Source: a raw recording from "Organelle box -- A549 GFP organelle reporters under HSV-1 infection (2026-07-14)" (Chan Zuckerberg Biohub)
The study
Live A549 human lung adenocarcinoma cells, each well carrying one GFP-tagged organelle marker, are left uninfected or infected with mCherry-tagged herpes simplex virus 1 (HSV-1) at MOI 3 and imaged on a spinning-disk confocal.

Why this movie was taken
It is one of 32 infected fields (wells C1, D1) filmed with this marker, alongside 16 uninfected fields (A1, B1), so that organelle, virus and nucleus can be followed together. It was not chosen for what it shows. Four panels of one field: top left, GFP-tagged NCLN (endoplasmic reticulum marker), a maximum projection that may not span the full cell depth; top right, label-free phase, one plane; bottom left, the virus's mCherry, which fills infected cells, one plane; bottom right, Hoechst (DNA), one plane. Six frames, at 0, 3, 6, 9, 12 and 15 h after virus was added; 0.351 µm per pixel. Cells can move, divide or detach unseen between frames. Fluorescence is shown at fixed contrast with gamma 0.7; the brightest parts can saturate. Bleaching, drift and focus are not corrected. Fields of one well may overlap and are not independent replicates.

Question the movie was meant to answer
Do the ER reporter, cell shape, viral mCherry and nuclear DNA stain change over 15 h after virus addition, and if so when and in which cells?

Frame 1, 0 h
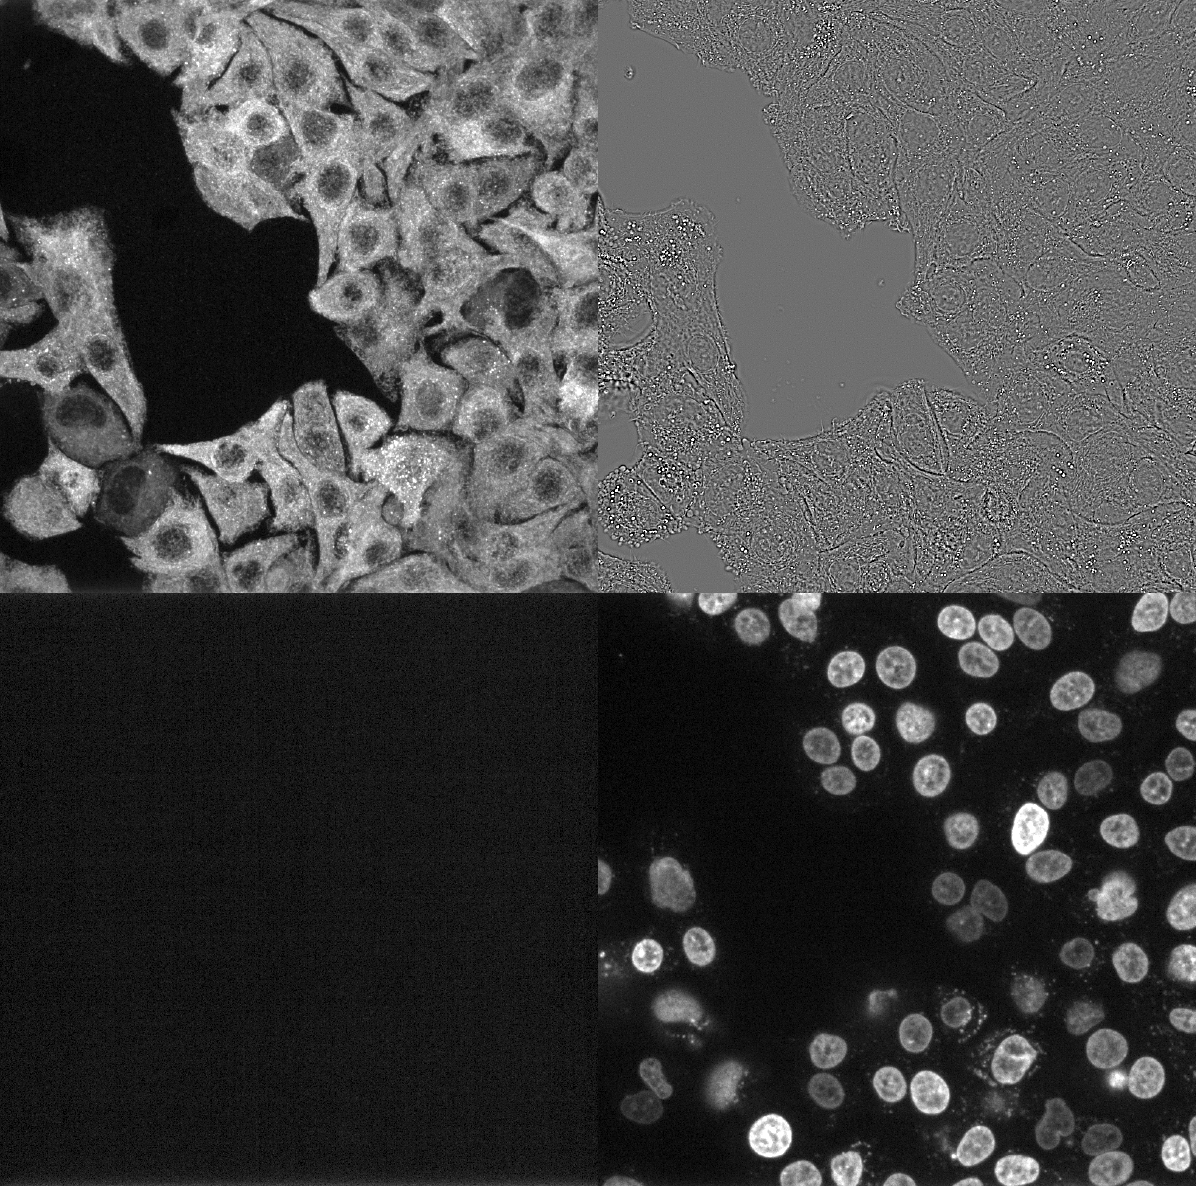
These A549 cells, an epithelial line from a lung adenocarcinoma, form a flat sheet with open ground beside it, and at time zero they show no sign of viral gene expression. Their ER carries tagged NCLN (nicalin), a membrane protein that, from other work, partners with TMEM147 and NOMO at the Sec61 translocon to help build multi-pass membrane proteins. The reporter fills the cytoplasm out toward the cell margins and dips over each nucleus, as expected of an ER continuous with the nuclear envelope. A few cells are much dimmer, probably from uneven reporter expression, and one near the gap is rich in bright puncta of unknown nature.

HSV-1 is known to deliver its genome to the nucleus, replicate there, make its glycoproteins on the ER and send capsids out through the nuclear envelope, so infection could alter both labelled compartments. mCherry needs viral gene expression to accumulate, so its background level now fits virus just added; it cannot tell us which cells have taken up particles.

Most nuclei are smooth ovals with textured chromatin, while some are lobed or unusually bright and some cells have Hoechst-positive specks around the nucleus. This variation precedes any detectable viral expression, so it is the baseline for judging later change.

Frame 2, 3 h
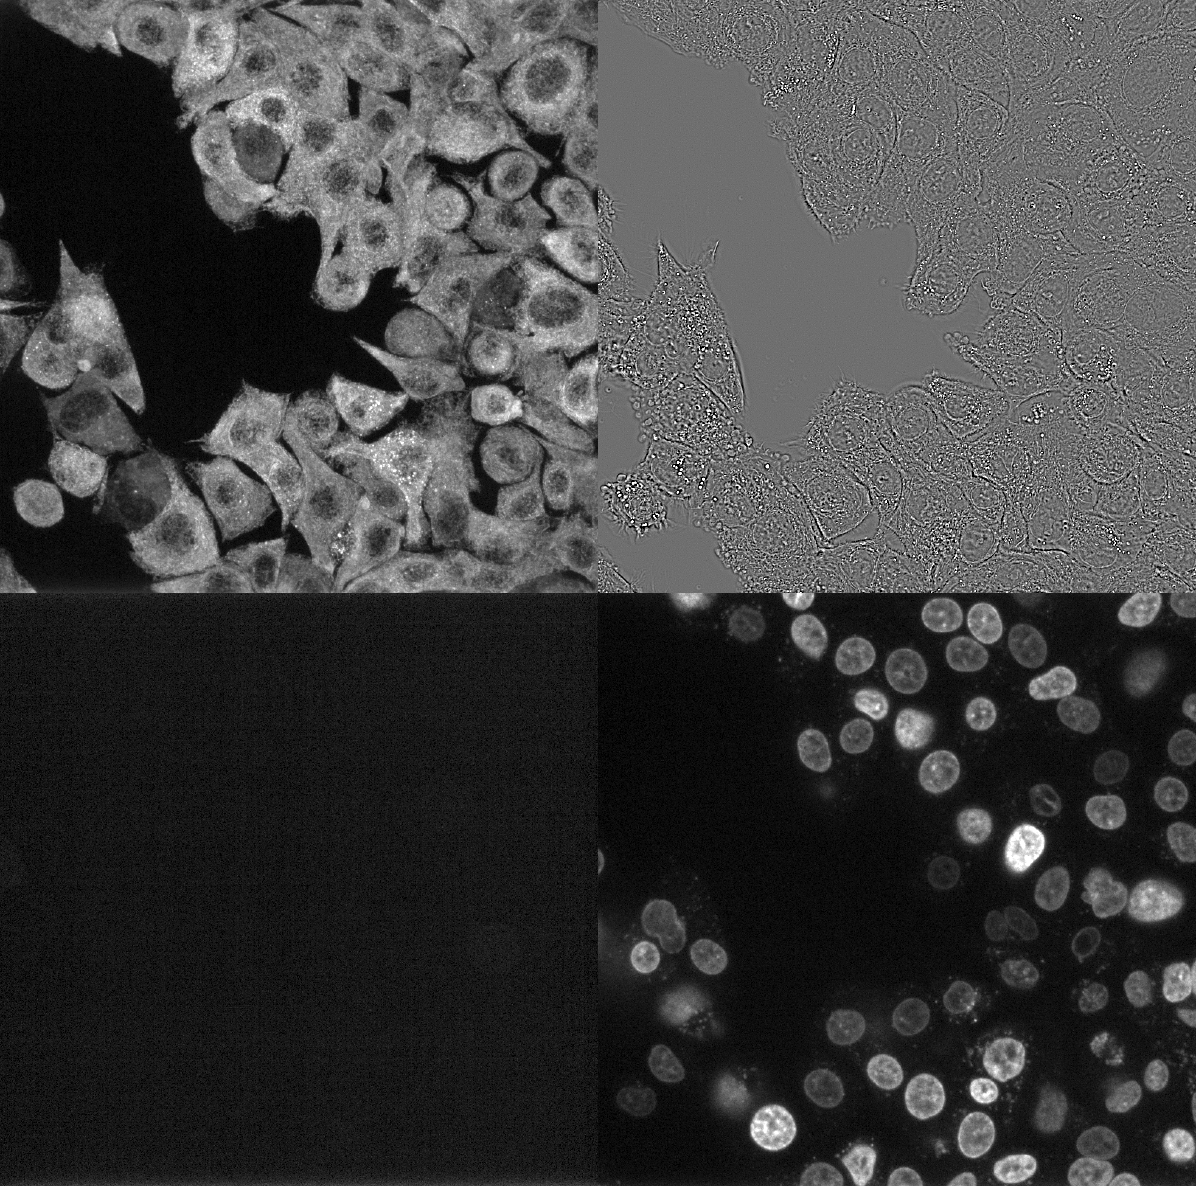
Some cells are pulling in and rounding up as the first trace of viral mCherry appears. Across the sheet, several cells have become compact discs with dark gaps around them, and the cluster across the open ground has drawn its broad margin into pointed spikes, as if its edge retracted while a few attachments held. HSV-1 is the likelier cause: two other infected fields also lost cell cover over these three hours, while uninfected fields with a usable image at this time gained it. A response to the inoculum itself remains possible. Mitosis is less likely for the discs whose nuclei still have an interphase outline.

The NCLN-labelled ER follows the cells' new shapes, packing around the nucleus in the discs while still filling the cytoplasm; the puncta-rich cell persists.

mCherry is just above background in two of the discs and probably a third cell at the field's edge; all other cells stay at background, which does not rule out expression below detection. Of the two faint discs, one has its DNA stain reduced to a thin rim and the other has a dim, patchy nucleus. That pairing favours early viral remodelling of chromatin there. In Vero cells, replication compartments begin to merge and push host chromatin outward at about 4 h (PMC6832731). Other dim nuclei stay ambiguous, since some were dim at the start and rounding may move them out of the single plane.

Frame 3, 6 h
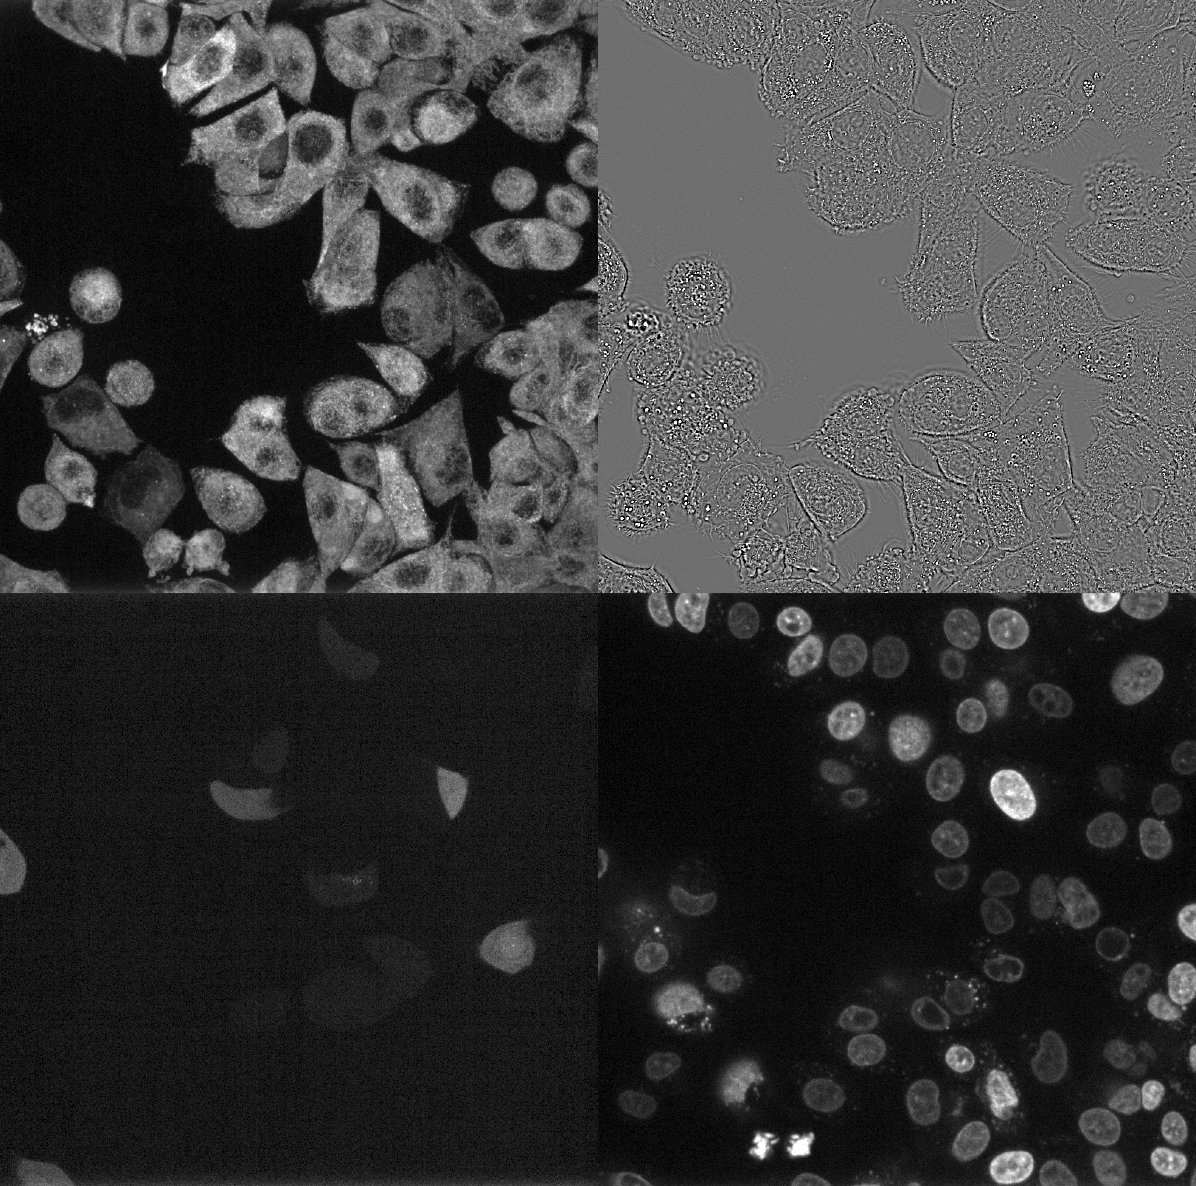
Viral gene expression is now clear in a minority of cells. mCherry fills roughly ten, and three of the brightest are the cells that were barely above background at 3 h, so the reporter builds from an early start. The range from faint to clear probably reflects differences in viral dose, entry time or host-cell state. One weakly positive cell already holds a few mCherry foci.

About half of the positive cells have remodelled nuclei. One of the brightest keeps its DNA stain as a rim around a dark centre, and dimmer ones have hollow nuclei. In other work, expanding HSV-1 replication compartments push host chromatin to the nuclear edge (PMC6832731), and that is the likely cause here. One isolated round cell has a half-moon nucleus while its mCherry is still at background, though this nucleus was lobed from the start.

The sheet is breaking into separate cells, and the spiked cluster has given way to rounded cells. Some fully round cells lack visible mCherry, so rounding does not track the reporter cell by cell. They may express too little or sit above its plane, or be rounding without infection. NCLN still fills the cytoplasm, with no ER change specific to mCherry-positive cells; bright granules near the rounded cells are probably cell debris.

Two small, blebbing cells joined by a narrow bridge, each with compact DNA, are probably finishing division without detectable mCherry.

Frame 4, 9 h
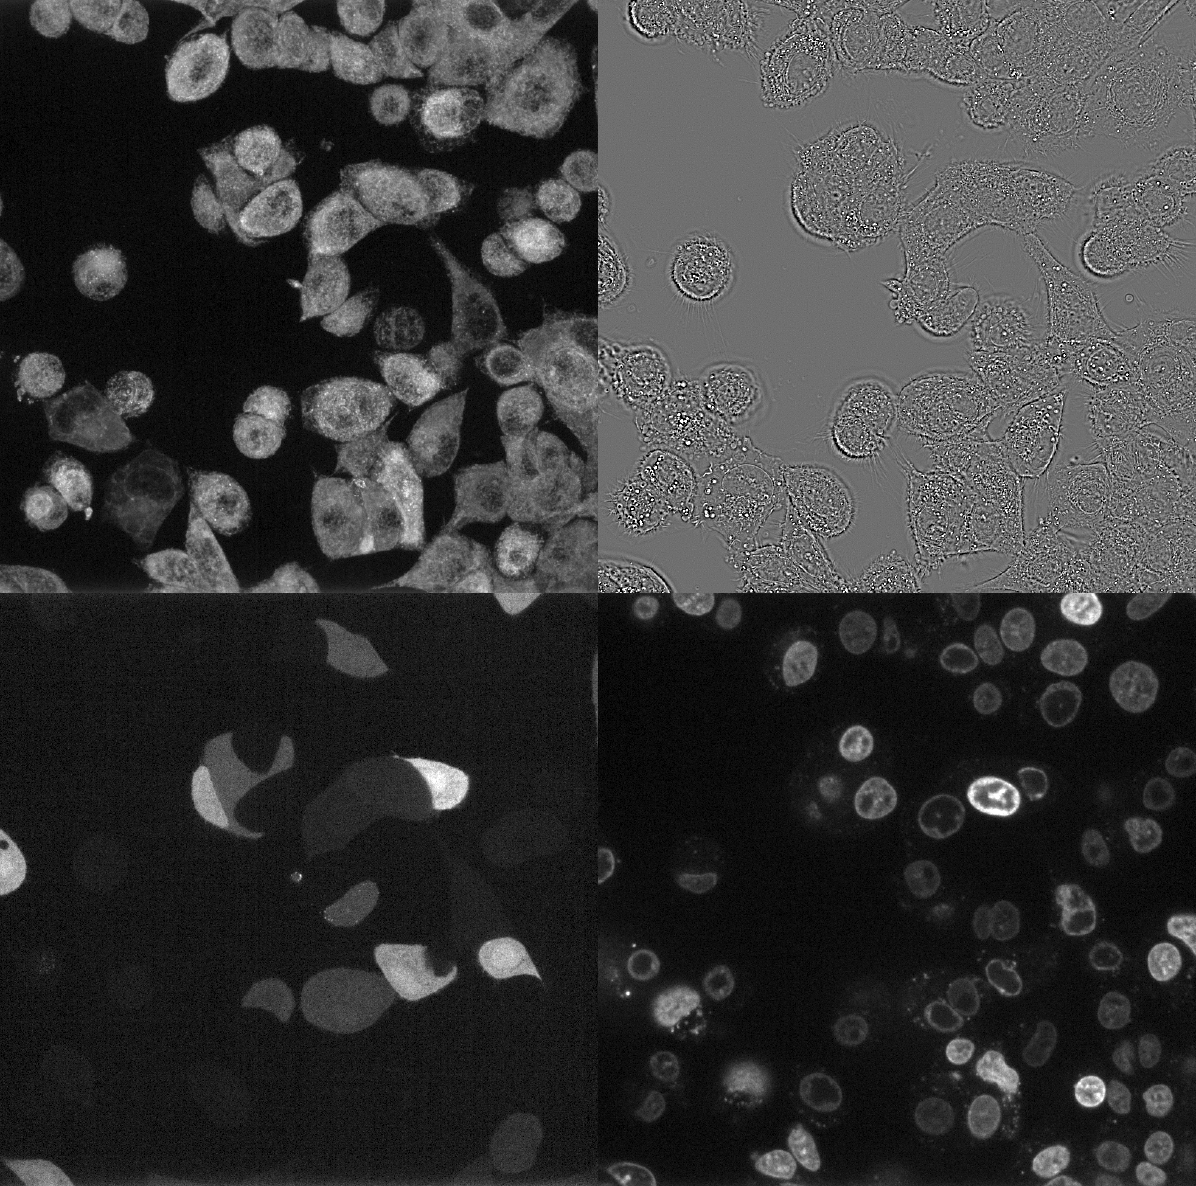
Viral gene expression is now building in cells that had already switched on and starting in others: mCherry is brighter in most earlier positives, and somewhat over twenty cells show it, counting the faintest, which now include the isolated round cell. This graded spread fits staggered infection and cannot yet be separated from secondary spread. In other work, onset varies by more than 3 h between cells under a common infection protocol (PMC5671993).

Nuclear remodelling advances too. A large nucleus, bright and evenly textured at 6 h, now has a dense DNA rim and clumps around dark voids; its cell carries only weak mCherry. A rounded cell in the upper sheet goes further: its nucleus, which showed dark holes at 6 h, is now a thin rim, yet its mCherry is still at background. Expanding replication compartments probably cleared these spaces, so chromatin displacement need not await strong reporter signal. More nuclei elsewhere are rim-stained.

Cells beside the gap have contracted into a tight mound, where a positive cell wraps two rounded, mCherry-dark neighbours with textured nuclei. NCLN mostly just follows cell shape, but two rounded cells, one barely mCherry-positive and the other still dark, now have a patchy, mesh-like ER, of uncertain cause.

The dividing pair has respread with interphase nuclei, supporting completed division.

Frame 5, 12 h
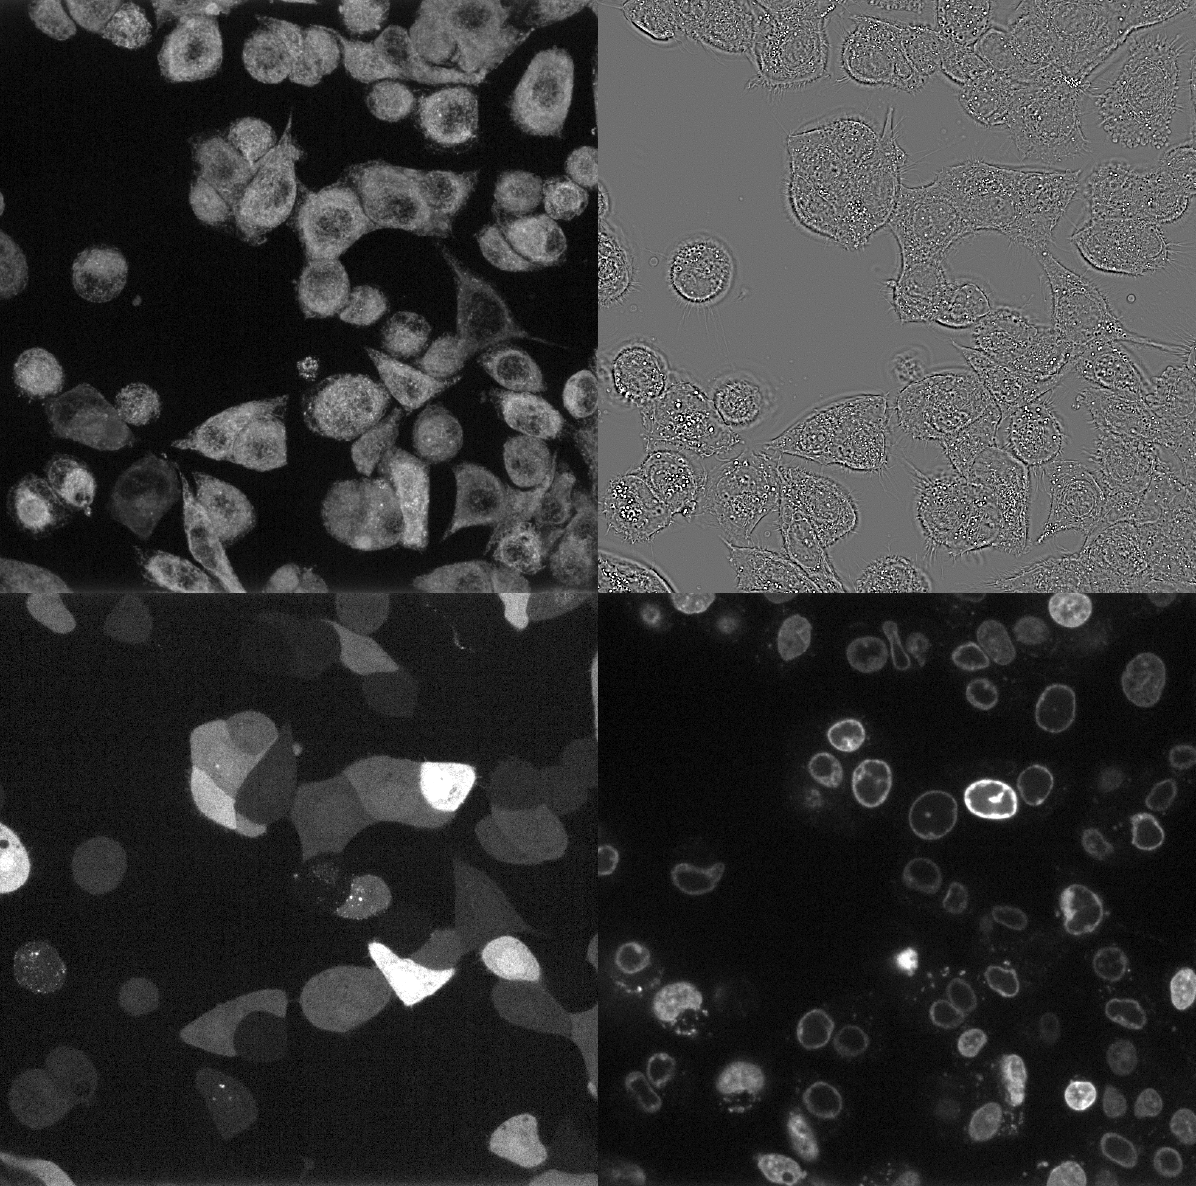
Viral expression is becoming the majority state. Some forty or more cells now carry mCherry, up from somewhat over twenty at 9 h, and most earlier positives are brighter. In the mound beside the gap, the two rounded, formerly dark cells have switched on while their textured nuclei became rim-stained around dark centres, probably as replication compartments expanded. The isolated round cell, barely positive at 9 h, is now clearly so. So some rounding did precede detectable mCherry in infected cells. At MOI 3 most cells should receive virus at the outset, favouring staggered primary infection, though spread remains possible.

mCherry foci now stand out in several cells. Some lie inside rim-stained nuclei, which could mark viral protein gathering at replication or assembly sites. The large bright nucleus has lost most of its inner DNA strands, leaving a rim and a small island.

Rounding is partly reversible: a rounded pair has respread with both cells positive, its footprint growing from about 400 to 650 µm², and one rounded cell of the mound has become angular. Several cells beside the gap remain mCherry-dark with largely DNA-filled nuclei, including two NCLN-dim ones. NCLN shows no consistent gain or loss with mCherry; one mesh-like cell is now clearly positive, the other barely so. A small granular body with very compact DNA is probably a dying cell's remnant.

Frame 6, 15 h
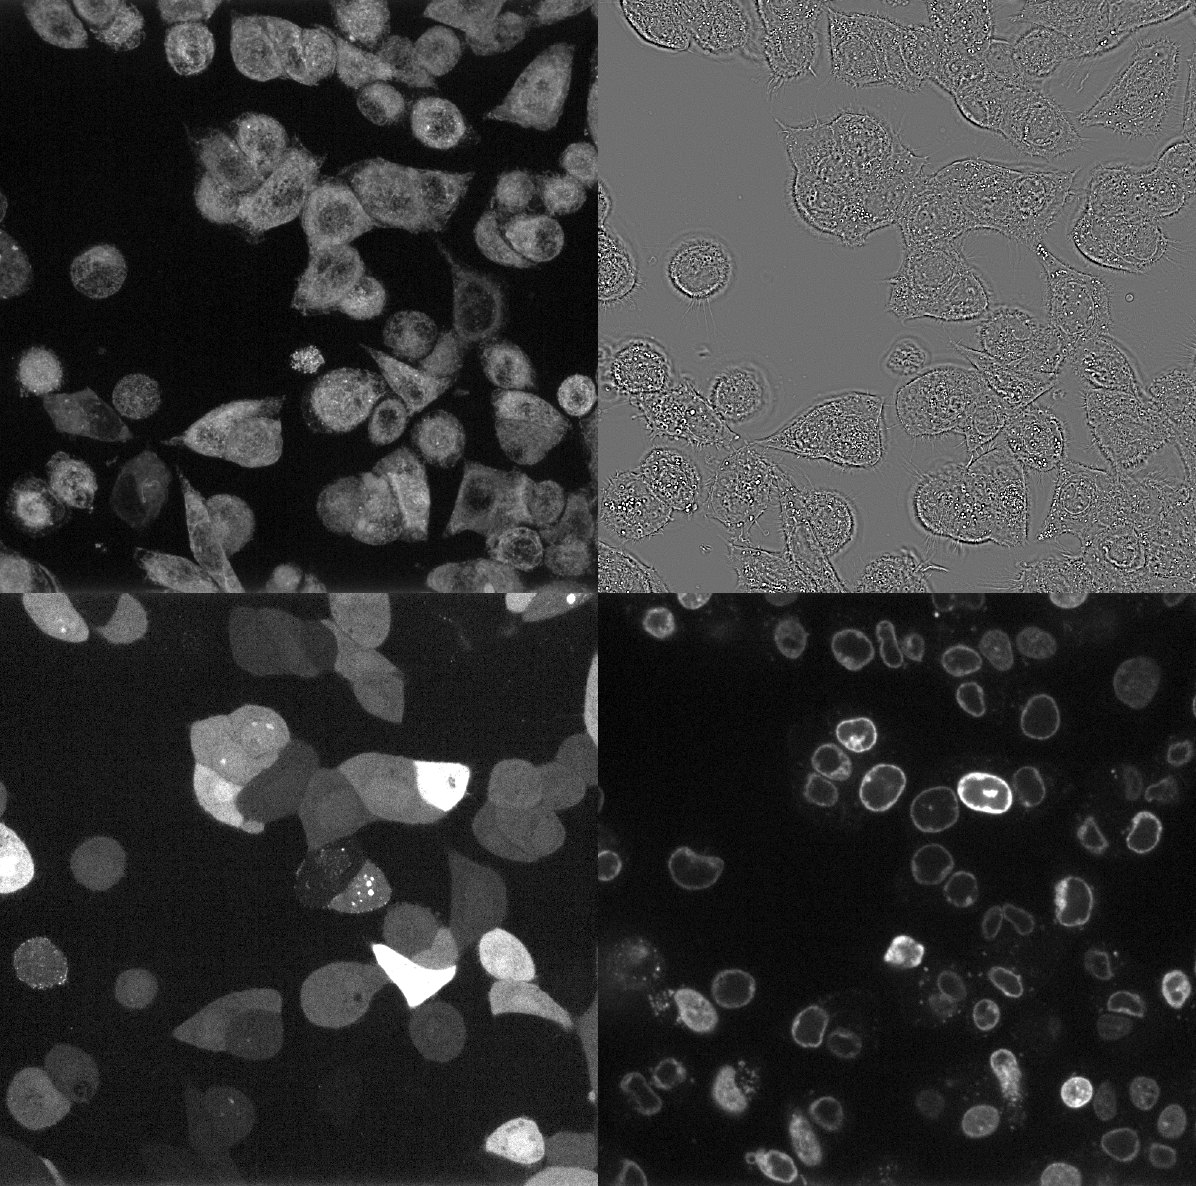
Viral expression is now intensifying more than it is spreading. Most positives have brightened, clearly so in the four-cell cluster across the sheet, while fewer than ten cells are newly positive. Both daughters of the earlier division are now weakly positive, so that division did not keep them free of viral expression. The mesh-like cell that was barely positive at 12 h is now clear, so both such cells proved infected; most positives still have an evenly filled ER, so this is not a general NCLN response. One mound cell's ER is now pitted by small round gaps, perhaps vacuoles.

The mCherry foci are growing. Several have enlarged inside the hollow nucleus of one cell of a touching pair, and a mound cell has two within its rim-stained nucleus. These could mark viral protein concentrating at assembly or replication sites; foci at the margin of a rounded cell are more likely trapped or taken-up mCherry.

Chromatin displacement now affects about half of the nuclei. The large bright nucleus keeps the rim and small island it had at 12 h. The rounded cell in the upper sheet still has a rim-only nucleus and no mCherry above background, so lack of reporter does not prove lack of infection. The two NCLN-dim cells beside the gap remain dark with DNA-filled nuclei, perhaps uninfected, restricted or delayed. Most infected cells remain attached, without widespread lysis.

